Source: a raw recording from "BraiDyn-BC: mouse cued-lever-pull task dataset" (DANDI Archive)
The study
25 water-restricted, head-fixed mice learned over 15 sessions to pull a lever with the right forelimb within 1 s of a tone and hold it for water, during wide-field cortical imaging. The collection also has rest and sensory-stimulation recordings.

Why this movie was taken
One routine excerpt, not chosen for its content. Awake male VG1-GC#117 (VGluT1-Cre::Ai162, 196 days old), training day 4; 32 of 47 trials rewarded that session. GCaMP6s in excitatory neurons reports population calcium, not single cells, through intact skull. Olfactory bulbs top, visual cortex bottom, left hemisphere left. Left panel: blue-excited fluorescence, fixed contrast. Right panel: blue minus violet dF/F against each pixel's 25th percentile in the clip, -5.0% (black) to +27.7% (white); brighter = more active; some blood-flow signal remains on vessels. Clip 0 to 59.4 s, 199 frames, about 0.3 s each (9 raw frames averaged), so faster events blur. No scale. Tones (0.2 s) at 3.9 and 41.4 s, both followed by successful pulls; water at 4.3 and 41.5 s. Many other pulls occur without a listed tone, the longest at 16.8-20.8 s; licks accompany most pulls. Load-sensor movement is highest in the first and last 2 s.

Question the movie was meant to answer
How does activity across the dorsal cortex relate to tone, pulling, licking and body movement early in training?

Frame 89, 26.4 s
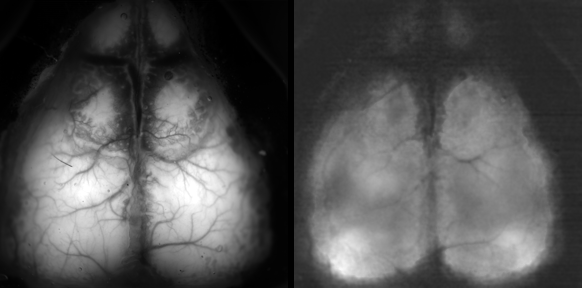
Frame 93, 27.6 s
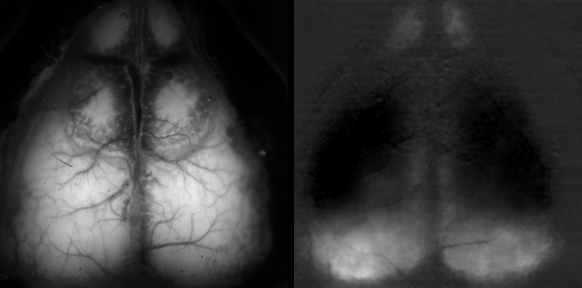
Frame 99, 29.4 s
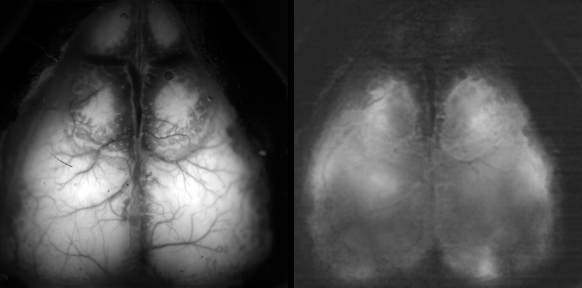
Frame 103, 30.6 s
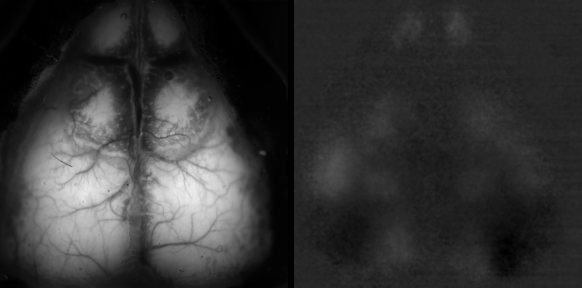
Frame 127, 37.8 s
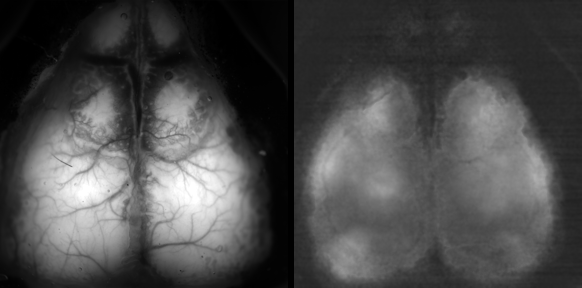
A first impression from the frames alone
A recurring midline network state appears before or at pull onset, with medial body and lateral visual areas low. Frames: at 25.2, 32.1, 33.9 and 40.5 s medial frontal foci and strips along the retrosplenial midline are raised together while both medial somatosensory territories stay darker; a small right lateral somatosensory focus joins at 25.2, 32.1 and 40.5 s, and lateral visual cortex is lowest at 40.5 s. The state is right-biased at 25.2 s and nearly symmetric later, so it is one layout with variable laterality. The notes describe its parts, but not retrosplenial cortex as a repeated member or the opposite behaviour of limb/trunk cortex. Knowledge: medial frontal, retrosplenial and whisker areas are anatomically connected. Inference: this may be a preparatory, whisking or internally directed state from which some pulls start, since pulls follow or coincide at 25.7, 32.1, 33.9 and 41.4 s.

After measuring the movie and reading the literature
Frontal and midline cortex active while limb cortex dips
In one minute of one mouse's lever-pulling, frontal cortex was several times brighter than limb-sensing cortex, with the midline strip joining in three of four episodes, but fewer than half of separate pulls (6 of 14) followed this pattern, it also occurred at rest, and it has not been shown to prepare pulls.

Untested first: no face or pupil video and no whole sessions were available, so neither whisking nor preparation can be decided. What is seen is a set of brief maps in one-minute clips from four mice, two task clips and one rest clip being from this animal.

At all four listed times medial frontal cortex and midline retrosplenial strips exceed medial limb/trunk cortex. At 25.2 and 40.5 s limb cortex is below baseline; at 32.1 and 33.9 s it merely lags. The right lateral somatosensory patch leads in three of four. At 31.8 s frontal cortex is up while retrosplenial cortex is not. The 25.2 and 33.9 s maps correlate at only 0.19, so "one layout" is too strong.

Blood-flow correction matters. In blue light alone limb cortex at 40.5 s is slightly above baseline, though still below its neighbours, and qualifying frames fall from 19 to 10. Frontal and lateral patches remain.

Whether frontal and retrosplenial cortex form one network depends on the test. Raw correlation is high (0.71-0.82) in six of six clips and survives removal of limb signal (0.22-0.74); removing a global signal leaves about zero in five of six. Behaviour-free ICA separates them in the main clip but yields one joint frontal, retrosplenial, limb-negative component in this mouse's day 12 clip, one of six clips. I favour partly separate components, with that result against me.

Pulls: 6 of 14 isolated pulls in this clip, and 5 of 13 on day 12, are preceded by the pattern. Limb cortex decays after each pull, so late frames qualify more easily. At matched elapsed time the excess persists in both of this mouse's task clips (0.50 v 0.18; 0.35 v 0.19), but not in three of three other mice or in rest. It is robust to threshold, but lost at the 1.5% threshold with a median baseline, and only 3 of 6 gaps in the main clip show a rise. In the main clip the surviving difference is lower limb signal, not higher frontal or retrosplenial signal, and it vanishes in blue-only means. At rest 6 of 8 runs led to no pull within 0.9 s.

The nearest paper opened, PMC9671502, already reports strong limb-cortex oscillations, pulls at narrow phases and a negative phase before pulls. PMC5328594 shows the barrel-motor motif. The source describes pull-aligned averages. Left as new is only the sub-second combination in one mouse.

Conclusion: real transient patterns, partly shaped by processing; a recurring preparatory state is not established.

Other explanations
1. Preparatory state (about 12%). For: 8 of 9 main-clip runs touch or precede a pull within 0.9 s; unmatched pre v far 0.31/0.04, 0.27/0.06, 0.35/0.16, 0.43/0.18 in 4 of 5 task clips; excess after matching in 2 of 2 task clips of this mouse. Against: only 6 of 14 isolated pulls in main and 5 of 13 in other4 are preceded (6/10 other2, 11/12 other3, 1/12 other5, 2/6 rest); after matching no excess in 3 of 3 other mice or in rest. Per gap: main 3 higher, 0 lower, 3 equal of 6; other4 4/1/4 of 9; other mice 3/1/4, 2/4/0, 1/3/5; rest 2/3/1. With a median baseline at the 1.5% threshold the excess is lost in main (0.90 v 0.82, p=0.36) and other4 (p=0.31); main recovers at 2-3%.
2. Whisking/facial movement driving the M2-lateral S part; compatible with the best explanation, untested. M2-right lateral S r 0.23-0.67 in 5 of 6 clips, 0.03 in other4.
3. Default-mode-like or internally directed state (about 12%). For: raw M2-RSC coupling, joint component in other4. Against: no joint component in the other 5 clips; brief.
4. Processing artefact as the whole cause (about 5%); as a contributor to the limb dip it is shown.

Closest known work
Nearest: PMC9671502 (opened), self-initiated lever pulls under widefield imaging. Same: limb cortex has high-power pre-movement oscillations and is generally most informative about pulls; pulls start at narrow phases; a negative phase precedes pulls after lockout; repeated pulls enforce oscillations. Left as new: only the sub-second spatial conjunction of M2, sometimes RSC and lateral S, against limb cortex, in one mouse's clips.
PMC5328594 (opened): barrel neurons linked to bilateral barrel and motor cortex. Same: M2-lateral S part. Differs: no lever task.
PMC5648115 (opened): awake GCaMP maps with separate cingulate, motor, somatosensory, retrosplenial networks. Differs: resting correlation, not events.
PMC11116703 (opened in passages): group ICA, retrosplenial components. Differs: anaesthesia/brain state.
PMC12307678 (opened in passages): the source, pull-aligned averages.
PMC13313688: abstract only, RSC in a context-dependent whisker task.
PMC8150331 and PMC9201596 could not be opened.

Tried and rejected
Template matching gave onset enrichment in main (p 0.006-0.02) but the templates came from those onsets (circular); other4 p 0.01-0.13 from one frame before to the onset frame, rest mostly non-significant. Unmatched pre-v-far test is confounded by time since the last pull. Global regression alone can manufacture negative or zero correlations; repeated with raw, limb-partial and ROI-excluding global signals, and results depend on that choice. ICA used 8 components on 60 s and one seed; several components follow the midline vessel. ROIs in other mice placed by midline offset, not atlas. Many uncorrected comparisons; windows hold only 11-79 frames.
PROCESSING: 25th-percentile baseline, 9-frame averaging, violet subtraction and choice of one minute per session could all alter the result: the baseline choice changes significance, subtraction deepens the limb dip, and averaging hides order below 0.3 s. They do not readily create focal M2 and lateral patches, which are present in blue-only values.

